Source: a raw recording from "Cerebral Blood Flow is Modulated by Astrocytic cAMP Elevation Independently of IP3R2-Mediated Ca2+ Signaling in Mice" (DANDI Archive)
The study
The authors ask whether a rise in astrocyte cAMP changes brain vessel diameter, and whether that needs calcium release through IP3R2. bPAC, a bacterial enzyme that makes cAMP under blue light, was expressed in mouse cortical astrocytes by AAV. Other recordings image astrocyte calcium or labelled plasma; IP3R2 knockouts, startle and whisker stimulation serve as comparisons.

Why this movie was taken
It is one of many recordings, here from an awake female IP3R2 wild-type mouse, 18 weeks, with bPAC in astrocytes. Somatosensory cortex is seen from above by one-photon macroscope (560 nm excitation). Astrocytic Pink Flamindo brightens as cAMP rises; vessels are dark and single cells are not resolved. Left: fluorescence, fixed contrast. Right: smoothed change from the first 18 s, mid-grey none, white brighter, black dimmer, ±12%. The clip is an excerpt, 0 to 119.2 s, 150 frames, each averaging 4 raw frames taken at 5 per second. Blue light is on from 18.9 to 19.9 s; the even flash then is light leak. Blood volume, movement and bleaching also alter brightness; neither motion nor bleaching was corrected. Scale not recorded; the picture may be rotated or mirrored.

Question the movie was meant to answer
Does fluorescence over the cortex and its vessels change after the blue-light pulse, and if so where, when and in which direction?

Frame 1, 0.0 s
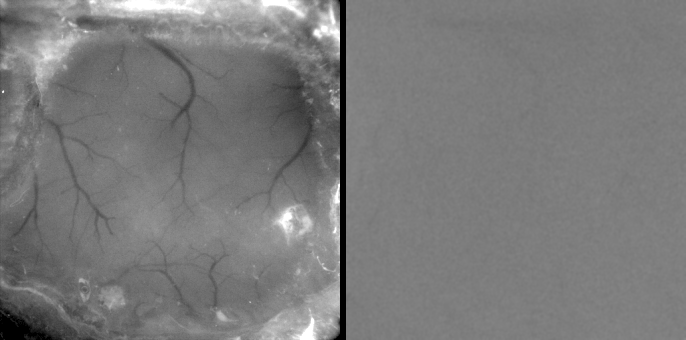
Astrocytes tile this patch of somatosensory cortex and wrap its vessels with their endfeet, so they lie between neurons and the blood supply. In other work, transmitters such as noradrenaline and adenosine raise astrocyte cAMP through Gs-coupled receptors, and cAMP then acts through PKA and Epac. Here bPAC bypasses those receptors: a blue pulse at 18.9 s should make astrocytes produce cAMP directly, and Pink Flamindo should brighten as it accumulates. Because this mouse keeps IP3R2, the main store-release channel in astrocytes, any calcium arm of the response is still available.

The pial vessels branch over the cortex as dark trees because haemoglobin absorbs the 560 nm excitation and the blood hides the labelled tissue beneath. The vessels therefore give a second readout: dilation or more blood would darken the tissue, opposing a cAMP rise, while constriction would mimic one. Arteries and veins cannot be told apart securely from this frame.

The system is at rest. The change map is almost uniformly mid-grey over parenchyma and vessels, so astrocyte cAMP and blood volume sit near their baseline averages; only a faint darker band follows the large vessel at the window's edge, probably from small blood-volume changes or movement. The diffuse glow reports sensor expression as well as cAMP, so its unevenness, including the bright patches near the margin, cannot be read as local cAMP differences.

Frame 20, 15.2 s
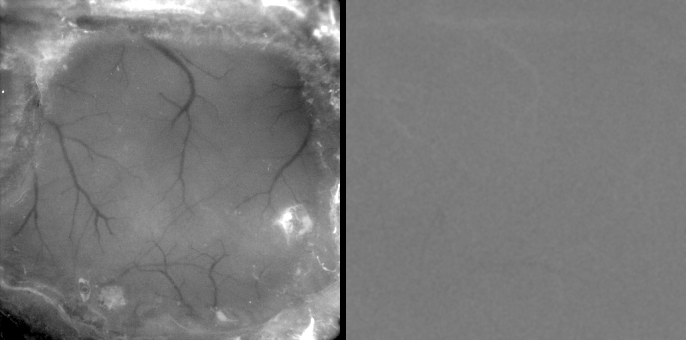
Astrocyte cAMP and blood volume stay at rest up to this point, still a few seconds before the blue pulse. The parenchyma remains close to mid-grey with no steady drift, so the 560 nm imaging light is not visibly driving bPAC into a progressive cAMP rise, and bleaching is small over this stretch. Brief swings of up to about 1%, as at 6.4 s, are shared with the window margin and so do not report astrocytes. A flat map is partly expected, because these seconds make up most of its own baseline.

The vessels are a little less quiet. The large vessel at the window's edge, slightly dark at the start, is now slightly light. From 13.6 to 15.2 s the central trunk, the lateral tree and the trunk on the opposite side lighten together by about 0.3%, while a thin vessel arching across the lower tree becomes about 0.2% darker. The brain does not shift measurably, so these are probably changes in the blood itself, such as vasomotion, the slow spontaneous changes in calibre known from awake cortex. The opposite signs hint that the arching vessel and the trunks belong to different vascular classes. These reversals do not build up, and they set the background that any response to the pulse must exceed.

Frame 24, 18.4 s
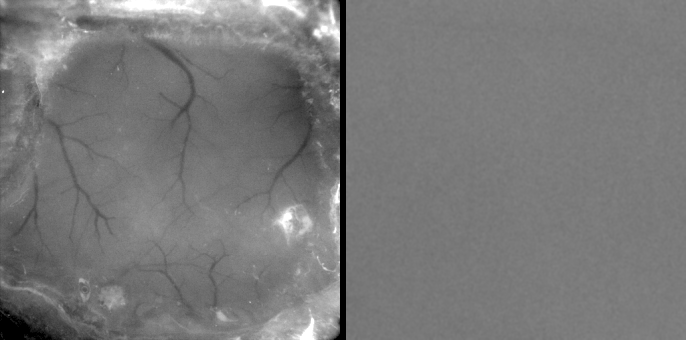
Astrocyte cAMP and blood volume remain at rest up to the edge of the blue pulse: the parenchyma stays close to mid-grey, and the even flash of light leak has not appeared. The whole field is very slightly dimmer at 18.4 s than a second or so earlier, but uniformly and within the flicker between frames, so it is not evidence of a fall in cAMP or a rise in blood volume.

The vessel traces have cleared. The central trunk went from faintly light at 15.2 s to faintly dark at 16.8 s, and by 18.4 s no vessel stands out. Vasomotion in awake cortex typically cycles over about ten seconds, so a reversal this quick fits it poorly. The brain still does not shift, so a brief change in how much blood the trunk holds, or in its oxygenation, is likelier than movement. A response to bPAC should therefore outlast these one-to-two-second fluctuations as well as exceed them.

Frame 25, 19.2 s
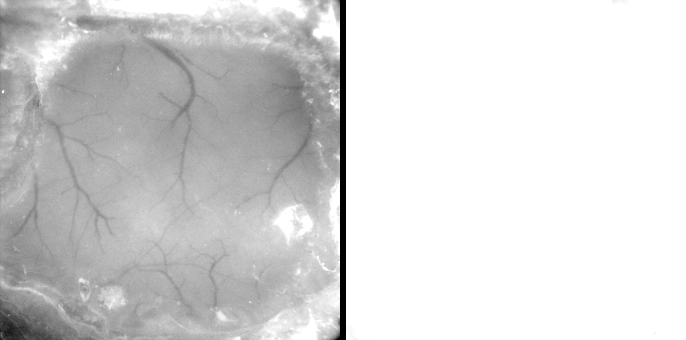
BPAC in the astrocytes is now being switched on: the blue pulse began at 18.9 s and is still running. Its flavin-binding domain absorbs the light and activates the attached cyclase, which turns ATP into cAMP. In other work this happens within about a second, and the enzyme stays active for roughly ten to twenty seconds in the dark, so most of the cAMP should be made after the pulse ends. Blue light scatters and is absorbed by blood, so superficial astrocytes are probably driven hardest, and those beneath large vessels less.

None of that cAMP can be read yet. The whole field brightens in one step and the change map saturates over parenchyma, vessels and the window margin alike, which is light leak rather than Pink Flamindo responding. The pial vessels keep their course and show no obvious change in calibre, though the leak lowers their contrast and would hide a small one.

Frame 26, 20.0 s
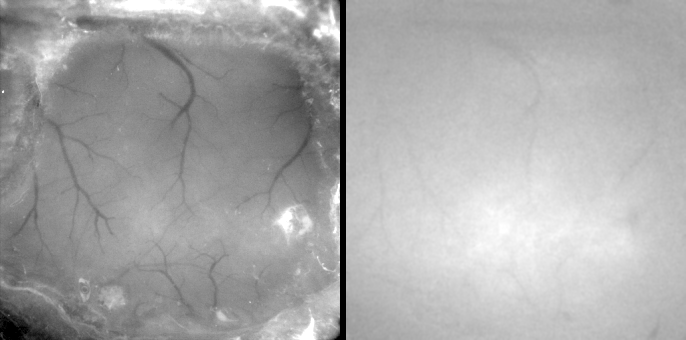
The astrocytes are probably already accumulating cAMP about a second after bPAC was switched on. The saturating flash is gone, but brightness has not returned to baseline. The strongest gain, close to the top of the map's range, sits over the lower central parenchyma, about 7% above the upper window margin, and fades gradually outward. That patch probably marks where bPAC and Pink Flamindo are co-expressed best or the light was strongest, rather than a wave of signalling.

Not all of this is cAMP. About a fifth of the flash's brightness remains even in the dark corner outside the window, so the last of the light leak evidently still falls within this averaged frame and adds a few percent everywhere. Sensors built on mApple, as Pink Flamindo is, might also brighten directly under blue light, although in cultured cells carrying Pink Flamindo without bPAC blue light caused little increase (PMC5544736). Persistence will be the test.

The vessels appear faintly darker than the tissue around them in the map, yet show no clear calibre change. Overlying blood diluting the tissue signal explains this as well as early dilation does.

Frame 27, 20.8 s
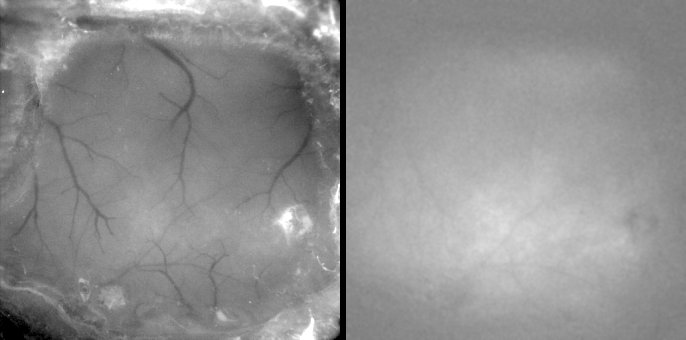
Pink Flamindo stays bright over the lower central cortex about a second after the pulse, while the excess at the upper window margin has largely gone. The fall since 20.0 s is about 3% over cortex and margin alike, as expected when a shared light leak disappears, so the lower central cortex still stands about 7% above the margin. That persisting gain fits cAMP building up in astrocytes, and it leaves little need for a fast-decaying direct effect of blue light on the sensor.

Some fine pial vessels are probably taking on more blood. An oblique branch between the central trunk and the lower vascular tree, and a vessel arching across that tree, were barely visible before and now darken in both views, while the map traces along the central and opposite trunks fade. This selectivity suggests arterioles starting to dilate, with those trunks perhaps veins. cAMP-driven astrocyte signalling is one possible cause; arousal is another, and so is a direct effect of light, since in mice without opsins blue light alone relaxes arteriolar muscle and leaves veins unchanged (PMC5290324). The brain has not shifted, so movement is unlikely, but blood shielding the newly brighter tissue could contribute, so the darkening must exceed that steady effect to count as dilation.

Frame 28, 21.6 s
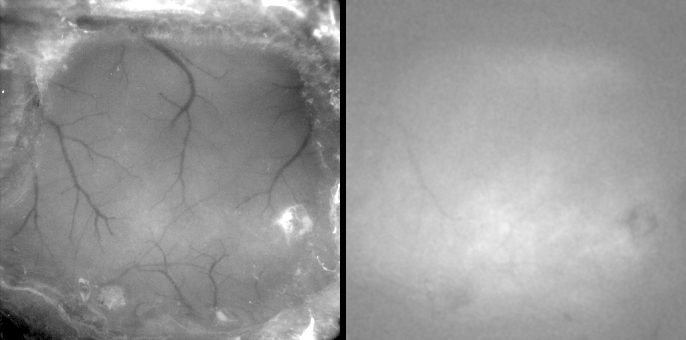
Astrocytes are probably still accumulating cAMP. Pink Flamindo had dimmed between 20.0 and 20.8 s as the light leak disappeared, and by 21.6 s it brightens again across most of the parenchyma, by about 1.5% over the lower central cortex. The upper margin gains about 0.6% and other margins nearly 1%, so roughly half of this step is shared by the whole field; the remainder, strongest where the gain was already largest, fits bPAC continuing to make cAMP in the dark. A drop in blood volume could add to it.

The vessels do not yet show lasting dilation. The oblique branch and the arching vessel have weakened only in part, so the darkening at 20.8 s may have been a brief arteriolar dilation. Meanwhile the trunk of the lateral tree is now darker in the map, with no clear widening. The brain has not moved, so this trunk probably holds slightly more or less-oxygenated blood, though it also shields tissue that is now brighter. The dark ring at the bright marginal patch sharpens because that patch gains less signal than the cortex around it.

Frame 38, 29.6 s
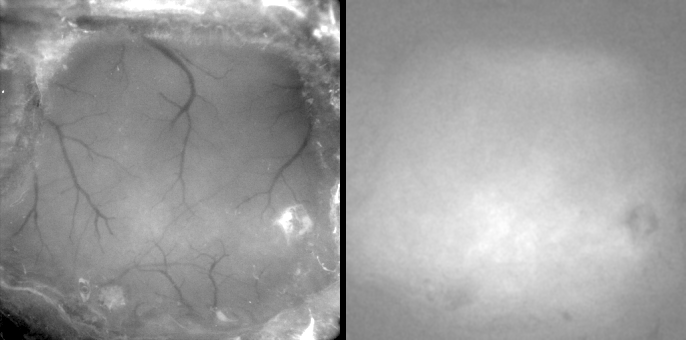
Astrocytes are holding raised cAMP, and probably still adding to it, almost ten seconds after the blue pulse. Pink Flamindo stays bright over the whole exposed parenchyma and edges up to about 10% over the lower central cortex by 29.6 s, while the upper margin remains within 1% of baseline, so lingering leak is now an unlikely source. bPAC staying active in the dark while phosphodiesterases clear cAMP slowly would explain this plateau. The gain deepens in place with no travelling front, which fits cAMP made locally within each cell.

The arterioles probably dilate once, briefly. The parenchyma dips by about 1% at 24.8 to 25.6 s and recovers by 27.2 s, partly with the whole field. The fine oblique branch is darkest from 25.6 to 28.0 s, the arching vessel darkens with it, and at 26.4 s the central trunk turns faintly light. Before and after this, at 22.4, 24.8 and 28.0 s, the lateral tree darkens, usually with the other trunks, and it has largely cleared by 29.6 s. These shared swings without any shift of the brain point to changing blood in the trunks. The steady part of the branch's darkening may be only blood shielding brighter tissue, and no sustained calibre change is established.

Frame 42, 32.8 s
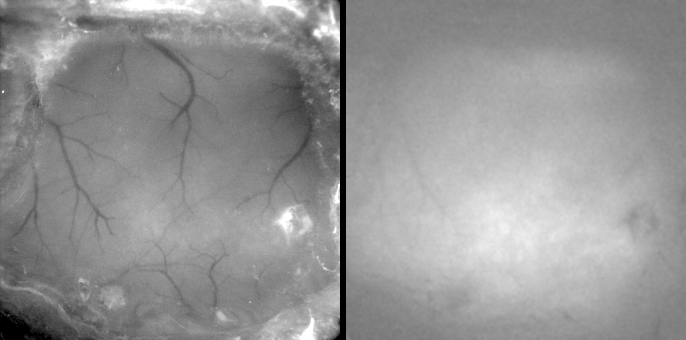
The astrocytes still hold cAMP well above rest about 13 s after the pulse, but the rise has probably stopped. Pink Flamindo reaches its highest level at 30.4 s, nearly 11% over the lower central cortex, and is about 9% by 32.8 s, dimming across the whole cortex. bPAC activity may be waning as phosphodiesterases catch up, but the window margin dims slightly too, so part of the loss is probably a field-wide fluctuation or bleaching. More blood over the tissue would also lower the signal.

The trunks may be filling intermittently. The lateral tree darkens at 30.4 and 31.2 s, when the central and opposite trunks join it, nearly clears at 32.0 s and returns at 32.8 s, without visible widening. Blood shielding the brighter tissue should give a steadier trace, and the brain does not move, so brief changes in venous blood content or oxygenation are likelier. Sustained dilation is still not shown.

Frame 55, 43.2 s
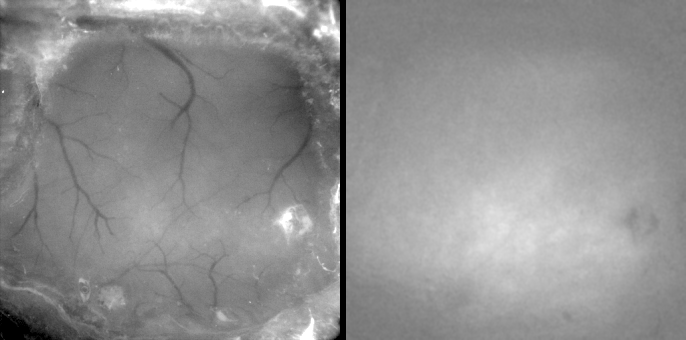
The astrocytes are now probably clearing cAMP faster than bPAC makes it. After a brief recovery at 33.6 to 34.4 s, Pink Flamindo falls gradually across the cortex. By 43.2 s, about 23 s after the pulse, the upper parenchyma is only modestly above rest, while the lower central cortex still holds the largest gain, about 8%. The bright region shrinks in place without spreading, as expected if each cell's phosphodiesterases degrade cAMP while bPAC returns to its dark state. The parenchyma loses more than the window margin, and the baseline was nearly flat, so bleaching alone is an unlikely cause. A slow rise in blood volume could still contribute.

The vessels show passing changes of two kinds. At 36.0 and 36.8 s the fine oblique branch and the arching vessel darken together while the upper central trunk lightens, probably a brief arteriolar dilation with better-oxygenated blood in the trunk. On either side of it, at 34.4, 37.6 and 40.0 s, the lateral tree darkens instead and then clears. The brain does not shift, so these are probably changes in the blood. No darkening outlasts a couple of seconds beyond the steady shielding of bright tissue, so sustained dilation is not shown.

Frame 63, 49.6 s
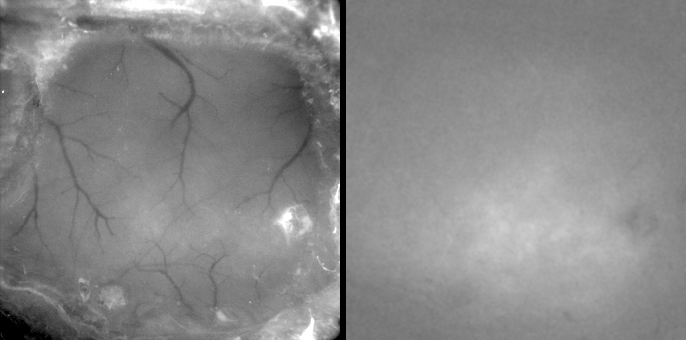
Astrocyte cAMP probably continues to fall, about 30 s after the pulse, as phosphodiesterases outpace the waning output of bPAC. Pink Flamindo recovers briefly at 44.0 s, then declines in small steps. By 49.6 s the upper parenchyma is close to rest, while the lower central cortex keeps a reduced but clear gain of about 6%. The region that gained most is the last to return, as expected if each area clears its own load; higher sensor or bPAC expression there would look the same. The small rebounds are shared across the field, so they are probably haemodynamic or illumination fluctuations rather than new bursts of synthesis. The margin dims a little too, so bleaching may exaggerate the decline.

The vessels still show no lasting calibre change. The clearest event is at 44.8 s, when the lateral tree, central trunk and lower tree all darken together for a single moment as the parenchyma dims by about 1%, which fits slightly more or less-oxygenated blood in the draining side. The fine oblique branch darkens only faintly, at 44.0 and again around 45.6 to 46.4 s, then fades. The upper central trunk looks faintly light at 46.4 s, too weak and brief to call constriction.

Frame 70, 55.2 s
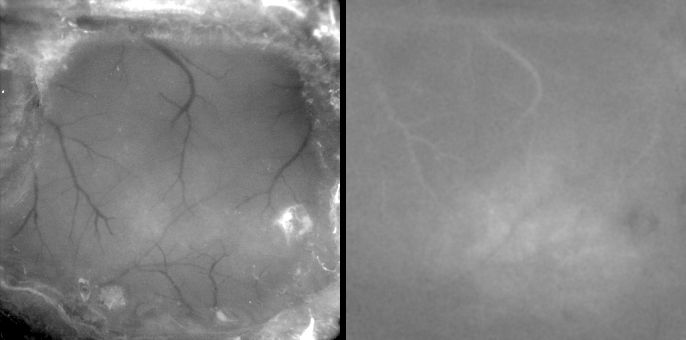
The vessels are probably entering a brief rise in blood flow, about 35 s after the pulse. From 50.4 s the central trunk lightens in the map, followed by the lateral tree and, faintly, the vessel on the opposite side. By 55.2 s the fine oblique branch across the brightest cortex has darkened in both views, and the arching vessel darkens with it. Defocus should lighten both kinds of vessel, so the opposite changes suggest arterioles dilating while veins carry better-oxygenated blood, which absorbs less at 560 nm. This strengthens the artery and vein guess from 20.8 s. Constriction of the trunks remains possible, especially as they lighten first: in other awake mice, running makes the large draining veins lose blood before the arteries fill (PMC11931294).

Pink Flamindo stays at about 6% over the lower central cortex to 53.6 s, then drops by about 2% across the parenchyma within two seconds, more than the window margin does. That is faster than the earlier decline, so added blood probably contributes alongside cAMP clearance. Spontaneous arousal could drive the flow as readily as the earlier cAMP rise.

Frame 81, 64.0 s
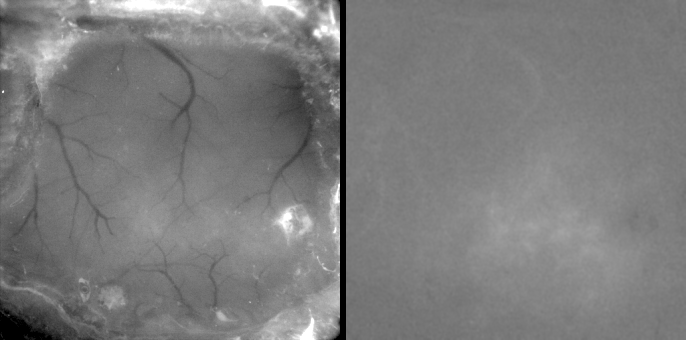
The vessels' brief rise in flow appears to be ending. The fine oblique branch and the arching vessel are still as dark at 56.0 s, when the central trunk is lightest, then weaken at 56.8 s and have lost the extra darkening by 57.6 s, so any arteriolar dilation lasted only two to three seconds. The parenchyma brightens again at 56.8 s as the branch weakens, supporting added blood, rather than cAMP loss alone, as a cause of the abrupt dimming at 55.2 s. The central trunk nearly clears at 57.6 s but lightens again at 58.4 to 59.2 s and, with the lateral tree, at 62.4 to 63.2 s, with little matching darkening of the fine branch. Oxygenated blood still draining could account for the first return, but the trunk also lightened before the branch darkened, so slight venous constriction remains possible.

Astrocyte cAMP probably keeps falling underneath. After the rebound, Pink Flamindo declines gradually, and about 44 s after the pulse the upper parenchyma is near baseline. The lower central cortex keeps a modest gain of about 2% in the same small patches, as expected from local clearance, with bleaching perhaps contributing.

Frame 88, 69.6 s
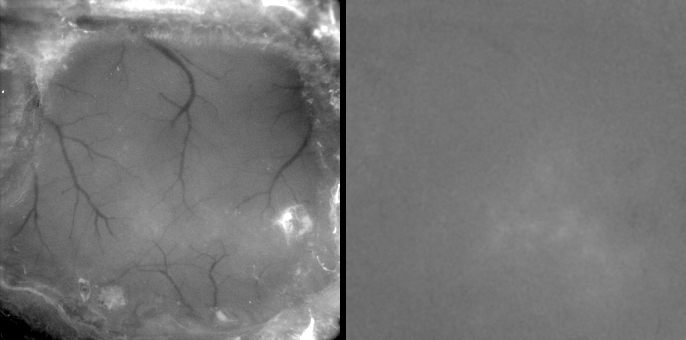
Astrocyte cAMP is probably close to rest over the upper parenchyma about 50 s after the pulse, while the lower central cortex keeps a small, shrinking gain. Pink Flamindo brightens slightly at 64.8 s and then declines unevenly, with the last step, at 69.6 s, dimming parenchyma and window margin together. cAMP clearance should spare the margin, so bleaching, illumination or blood volume probably adds to this fall, and the upper cortex dipping slightly below its starting brightness does not show cAMP below rest. The surviving contrast between lower central and upper cortex is better evidence of cAMP still being cleared.

The vessels return to near baseline. The central trunk lightens most at 64.8 s and largely clears by 69.6 s; the lateral tree lightens at 64.8 and 68.0 s but not steadily between. The fine oblique branch darkens only faintly at 64.8 s and the arching vessel hardly at all, so these episodes give little support for arteriolar dilation behind the trunk lightening. Small changes in venous calibre or oxygenation would fit, since the brain does not shift.

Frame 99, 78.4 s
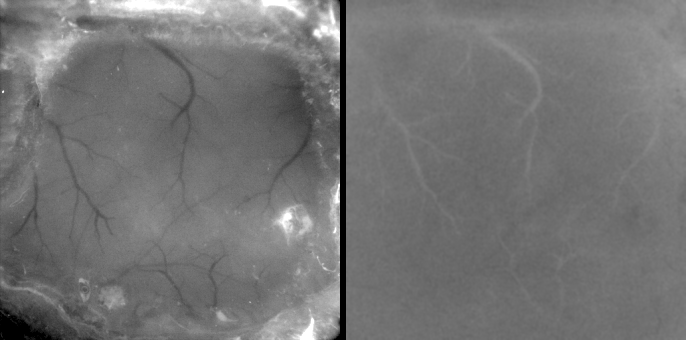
A new vascular event, stronger than the one near 55 s, begins almost a minute after the pulse. The central trunk and lateral tree lighten clearly by 76.8 s, with traces already in the lower tree. By 78.4 s the opposite trunk and much of the lower tree have joined them, while the fine oblique branch stands out darker in the fluorescence and the parenchyma dims. Arteriolar dilation with better-oxygenated blood draining through veins fits this pairing, which I discounted too readily at 69.6 s. The trunks lighten a second or two before the branch is clear, and the upper margins, with the large vessel along the window's edge, brighten at 77.6 s without any sideways shift of the brain. In awake mice, running first empties large draining and dural veins and only then fills the pial arteries (PMC11931294), so early venous narrowing may contribute. Spontaneous arousal or locomotion is a likelier trigger than cAMP made so long ago, but behaviour is not shown.

Before this, astrocyte cAMP was probably nearing rest: Pink Flamindo's lower central gain shrank gradually to a trace, about 1% above the margin, by 75.2 s. Its disappearance by 78.4 s cannot be credited to clearance alone, because added blood would also mask it.

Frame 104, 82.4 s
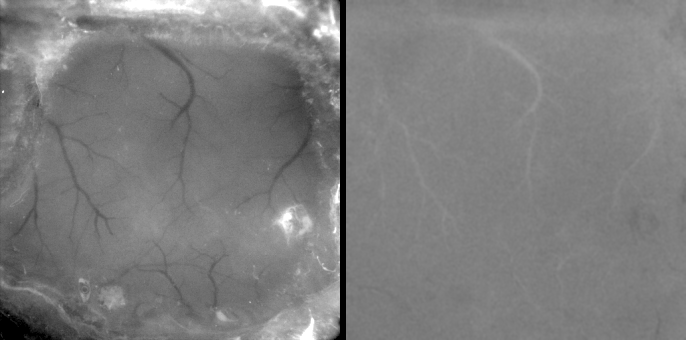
The pial arterioles probably dilate briefly, peaking near 79.2 s, and are back near rest by 80.8 to 81.6 s. The fine oblique branch and a transverse vessel arching across the lower tree darken together in the map, and the oblique branch looks about a tenth wider, while the trunks and a lower branch the arch crosses become lightest. Opposite changes where two vessels cross are hard to explain by defocus or lighting, so this is the best evidence yet that the dark set is arterial and the light set venous. The trunks lose about a fifth of their contrast without measurably narrowing, which favours better-oxygenated blood over constriction. They weaken as the arterioles clear but stay light at 82.4 s, as expected if oxygenated blood is still draining. Their early lightening may add a small early loss of venous blood, too slight to show as width.

The parenchyma is dimmest at that peak and near baseline by 82.4 s, so added blood probably caused most of the dip. Pink Flamindo's lower central gain does not visibly return as this masking lifts, suggesting astrocyte cAMP is now close to rest, although uncorrected bleaching could hide a small remainder.

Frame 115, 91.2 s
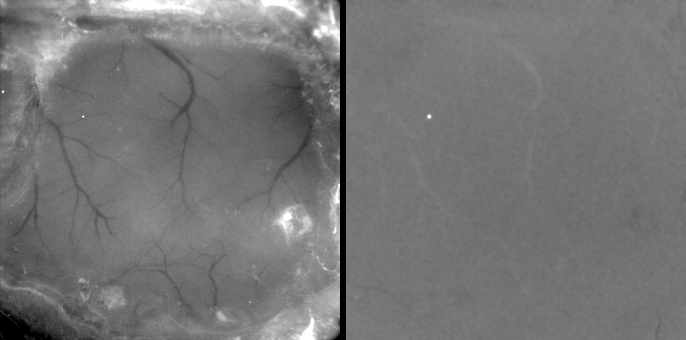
The astrocytes show no renewed cAMP rise and are probably near rest about 70 s after the pulse. Pink Flamindo stays close to its starting brightness across the parenchyma, without the lower central gain returning. The field dims at 84.0 s, brightens by 89.6 s and ends about 1% below baseline, but the window margins swing with it, so illumination or blood volume explains these changes better than cAMP, with bleaching perhaps lowering the end level. The isolated bright point present from 83.2 s is probably a particle, not an astrocyte making cAMP.

The vessels keep fluctuating weakly. The central trunk and lateral vessel fade at 84.0 s, lighten again between 87.2 and 89.6 s and weaken after it, with no darkening of the fine oblique branch or arching vessel. This return weakens my reading at 82.4 s of lingering venous drainage. At 89.6 s tissue, margin and trunks brighten together, unlike during the 79 s dilation, so slightly less blood or a change in illumination fits better than another dilation; the brain does not shift.

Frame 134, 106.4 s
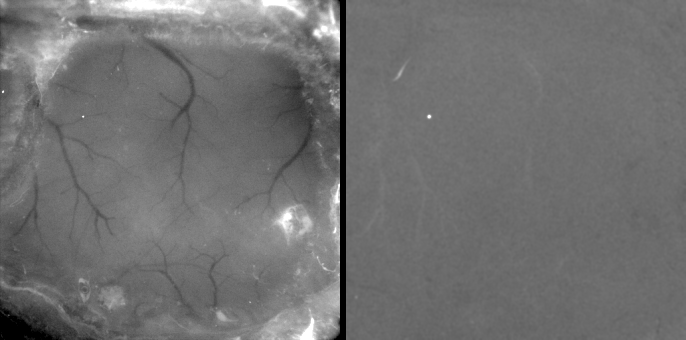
The astrocytes probably remain at resting cAMP about 87 s after the pulse. Pink Flamindo shows no renewed gain over the lower central cortex. The parenchyma dims at 96.0 s, recovers slightly by 99.2 s and dims again by 101.6 s, ending slightly below its starting level. The window margins follow the same course, so these swings fit illumination or blood volume better than cAMP turnover, with bleaching possibly lowering the end level.

The vessels still fluctuate without sustained dilation. From about 98.4 to 101.6 s the arching vessel, probably arterial, turns faintly light on and off, the reverse of its darkening near 79 s, and at 98.4 and 101.6 s the central trunk is nearly clear. By 104.0 s the arch has lost that trace and the trunk and the lateral tree's oblique branch are light again. A slight arteriolar narrowing followed by a return would fit. At 106.4 s a steeper branch and the outermost lateral vessel stand out instead; because the brain does not shift, this is probably blood changing unevenly among branches.

A bright streak beside the upper lateral margin appears by 101.6 s and lengthens by 106.4 s. Its isolation suggests shifting marginal tissue or material under the window, not astrocytes making cAMP.

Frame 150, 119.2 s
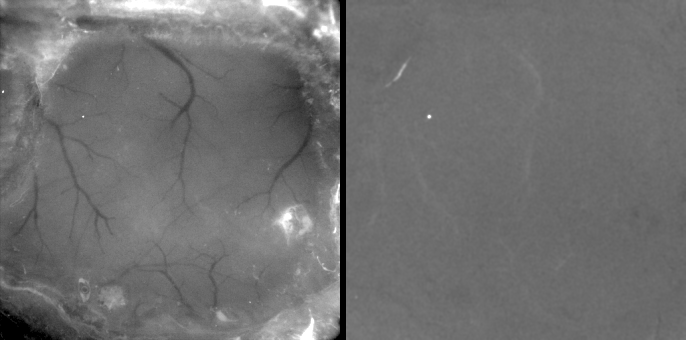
The astrocytes probably stay at resting cAMP to the end of the clip, about 99 s after the pulse. Pink Flamindo shows no new gain. The parenchyma ends about 2% below its starting brightness, but the window margins end just as low, so bleaching or falling illumination is a likelier cause than cAMP below rest.

The veins, if the trunks are veins, go through one more brief change. The trunks are nearly clear at 110.4 s, lighten together at 112.0 to 112.8 s along the central trunk, lateral tree and opposite vessel, then fade unevenly to faint traces. The brain does not shift, and branches of every orientation lighten. The oblique branch and arching vessel darken only slightly at 112.8 s, and the parenchyma does not dim, unlike near 79 s. Better-oxygenated or less venous blood would fit, with at most a weak arteriolar dilation behind it.

Overall, the pulse is followed by a probable astrocyte cAMP rise that is strongest over the lower central cortex and lasts tens of seconds. The vessels show only transient fluctuations, clearest near 55 and 79 s, with no sustained calibre change that can be tied to it.

